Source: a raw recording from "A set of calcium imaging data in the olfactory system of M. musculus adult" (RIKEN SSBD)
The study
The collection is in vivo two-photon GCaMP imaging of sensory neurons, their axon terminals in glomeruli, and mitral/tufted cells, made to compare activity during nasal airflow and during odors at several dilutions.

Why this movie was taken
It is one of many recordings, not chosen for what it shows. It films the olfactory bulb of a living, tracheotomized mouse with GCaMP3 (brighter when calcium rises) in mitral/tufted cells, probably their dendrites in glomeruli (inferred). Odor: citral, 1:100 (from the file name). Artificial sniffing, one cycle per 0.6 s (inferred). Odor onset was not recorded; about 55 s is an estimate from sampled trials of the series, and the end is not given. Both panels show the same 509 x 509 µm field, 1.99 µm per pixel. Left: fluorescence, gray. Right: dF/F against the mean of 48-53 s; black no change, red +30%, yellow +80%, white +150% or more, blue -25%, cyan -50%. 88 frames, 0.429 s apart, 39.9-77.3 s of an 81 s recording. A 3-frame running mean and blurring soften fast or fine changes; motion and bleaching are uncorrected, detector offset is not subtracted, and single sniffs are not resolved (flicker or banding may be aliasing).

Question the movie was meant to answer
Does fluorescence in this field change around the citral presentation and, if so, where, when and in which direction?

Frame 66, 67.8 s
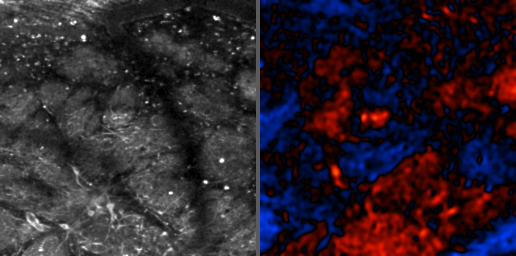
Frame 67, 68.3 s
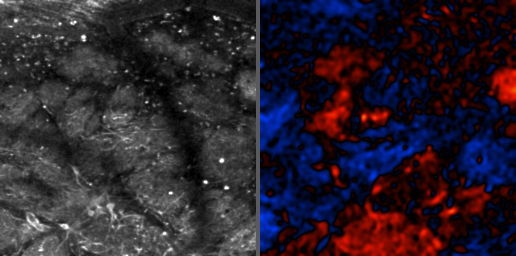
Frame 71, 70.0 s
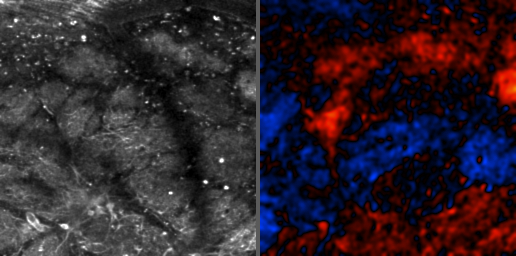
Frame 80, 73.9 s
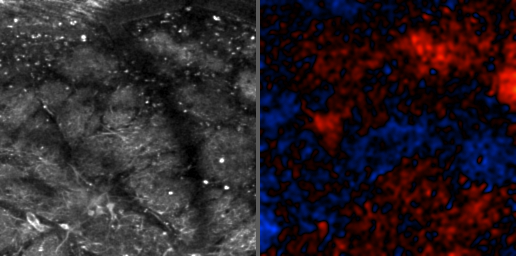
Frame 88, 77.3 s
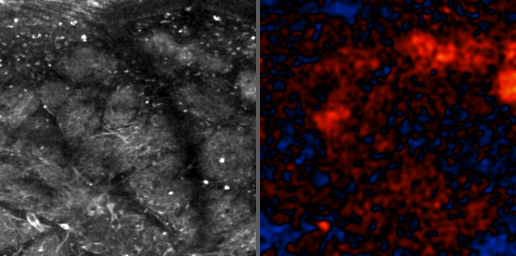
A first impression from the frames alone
Glomeruli barely or briefly excited by citral hold a calcium rise for about 10 s after the main response collapses. Seen: the far-margin glomerulus gains only a few percent during citral, then reaches about +20-30% as the leader collapses and is still raised in the last frame. The elongated glomerulus has a brief onset rise of about +25%, fades, then rises again roughly a second after its neighbour and stays near +10-20%. Known: GCaMP3 decay after one burst is much shorter than 10 s. Inference: mitral/tufted dendrites there are in a new sustained state. Possible causes are release from inhibition, a lasting gain in sniff-driven input, or residual odor at receptors that prefer low concentration or were blocked at high concentration. The recording ends before the state does.

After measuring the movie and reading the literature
One smell glomerulus stays bright after odor ends
In one mouse, a cluster of olfactory-bulb output-cell dendrites that barely responds to citral brightens by about a third as the main response collapses and stays bright for at least 9 seconds, in both of two recorded trials, while a few other clusters brighten again less lastingly.

First, what could not be tested: there is no odor trace, blank-air trial, axon recording or stimulus log, the excerpt stops at 77.3 s, and everything comes from one field with two citral trials. The effect is seen; its cause is not.

Citral drives most of this field for about 12 s. When that response collapses near 67.5 s, 6 of 19 measured regions (5 of 18 structures) brighten again in both trials; 13 do not pass the test. The strongest is the right-margin glomerulus, silent at onset and only 5-6% above baseline late in odor. It reaches 33-34% and is still near 30% at 74-77 s in both trials, with trace correlation 0.985. It is the only 1 of the 6 that keeps over 80% of its rise in both trials. The elongated neighbour responds at onset, falls to baseline, and rises again to 16-18% about 0.7-1.1 s after the far-margin one. In Citral_5 it fades to 2% by the last frame, which speaks against the first reader's joint 'sustained' claim. A right-top edge glomerulus behaves similarly; an upper-left glomerulus and a corner overshoot more briefly.

Drift and display do not explain it: shifts stay under half a pixel, shifted baselines predict under 2%, inner columns give the same rise, and the independent gray panel agrees once its floor is restored. Puncta contrast falls about 5%, a small focus or background change. A 3-frame mean cannot make a plateau, but it hides which of leader fall and far-margin rise came first.

Cause is inference. Sensory drive during washout (about 45%) fits the late-odor creep of the far-margin signal and late re-rise of the leader and bottom-right glomeruli. Against it, five odor-excited regions sit at or below baseline, and one drug study argues against presynaptic control of M/T suppression (PMC8578712), though another links suppression to reduced glutamate (PMC8059884). Rebound (about 40%) fits 2 of 3 suppressed regions, but not the third, nor the three rising structures that were not below baseline late in odor. A lasting circuit state is possible and untested.

The nearest opened paper, PMC3578271, reports transient OFF responses in 2% of 91 glomerular regions; PMC4219419 reports occasional mitral off-responses after 15 s odors. What remains is the duration, at least 9 s, in one glomerulus. The likely source article could not be opened, so it may already be plotted there. I score it a well-repeated new case of a known kind.

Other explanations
Release from inhibition / rebound, about 40%. For: timing matches leader collapse; 2 of 3 regions suppressed during odor (upper-left -3% to +9%; bottom-right corner -25% to +6%) overshoot in both trials. Against: the third (bottom-left, -13%) does not; the most suppressed pixels average about -3% afterwards in both movies; and the 3 other structures that rise, including the largest, were not below baseline late in odor. Inhibition masked by excitation cannot be seen. Different structures may have different causes.

Lasting intrinsic state or raised gain to sniff-driven input, about 10%. For: slow far-margin decline. Against: nothing isolates it; excerpt ends at 77.3 s.

Motion, focus, bleaching, glare, about 2%. For: slight x drift, about 5% punctum contrast loss, region at the frame edge. Against: steep offset-locked rise in both trials, inner-column result unchanged, shift model under 2%.

Airflow or valve change at offset, about 3%: no stimulus log, not excluded.

Excerpting and averaging: the 3-frame mean smears timing by about 0.4 s, so far-margin-to-leader order is unresolved, but cannot make a 9 s plateau. Baseline choice is not responsible: 40-47 s is within 2% of it. The unsubtracted detector offset would shrink, not create, dF/F.

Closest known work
Nearest: PMC3578271 (opened): 2% of 91 responding glomerular regions, and 3% of responding juxtaglomerular cells, had OFF calcium responses, verified with three durations; 4 of 7 inhibited cells rebounded; some ON cells become inhibited at high concentration. Same: offset-locked glomerular rise. Different: synthetic dye, 2 s pulses, transient.

PMC4219419 (opened): two-photon, 15 s odors, anesthetized mice; mitral cells occasionally showed off-responses, GL-INs rarely, none in almost 1000 external tufted cell-odor pairs. Different: somata.

PMC8059884 (opened): glutamate onto M/T dendrites; suppressed M/T calcium nearly always matched suppressed glutamate, favoring an input account. No OFF plateau in the parts read.

PMC8578712 (opened): M/T suppression persisted under CGP35348, against presynaptic inhibition as its cause.

PMC6397952 (opened): M/T spikes report downward concentration steps; at most 2-fold, sniff timescale.

PMC11908152 (opened): many M/T glomeruli decline at high concentration; measured during odor.

PMC13116878 (opened): airflow responses in about half of glomeruli, citing Iwata 2017.

PMC3610170 (opened): in awake mice sniff bursts can mimic offset responses; less likely under artificial sniffing.

Left as new: an M/T glomerular OFF plateau of at least 9 s after near-silence during odor, in 1 glomerulus.

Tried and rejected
Raw gray dF/F: overestimate from the display floor. Duplicate movie: rejected. Drift or edge motion: rejected. Lag of the elongated glomerulus as surround contamination: rejected, the lag survives subtraction, though its onset amplitude halves (about 20-24% to 12-14%), so part of the onset is shared background. 'More suppression, more rebound': not supported overall, but 2 of 3 suppressed regions do overshoot. Response size during odor does not predict the offset level across 19 regions (late odor r = -0.12, -0.17; onset r = -0.40, -0.41). The triangular left glomerulus stays at 10-14% but was already so during odor, so it is not counted; leader's 'held' flag in a check is meaningless because its post level is zero. Bottom-region half-rise not used, target window unsuitable.

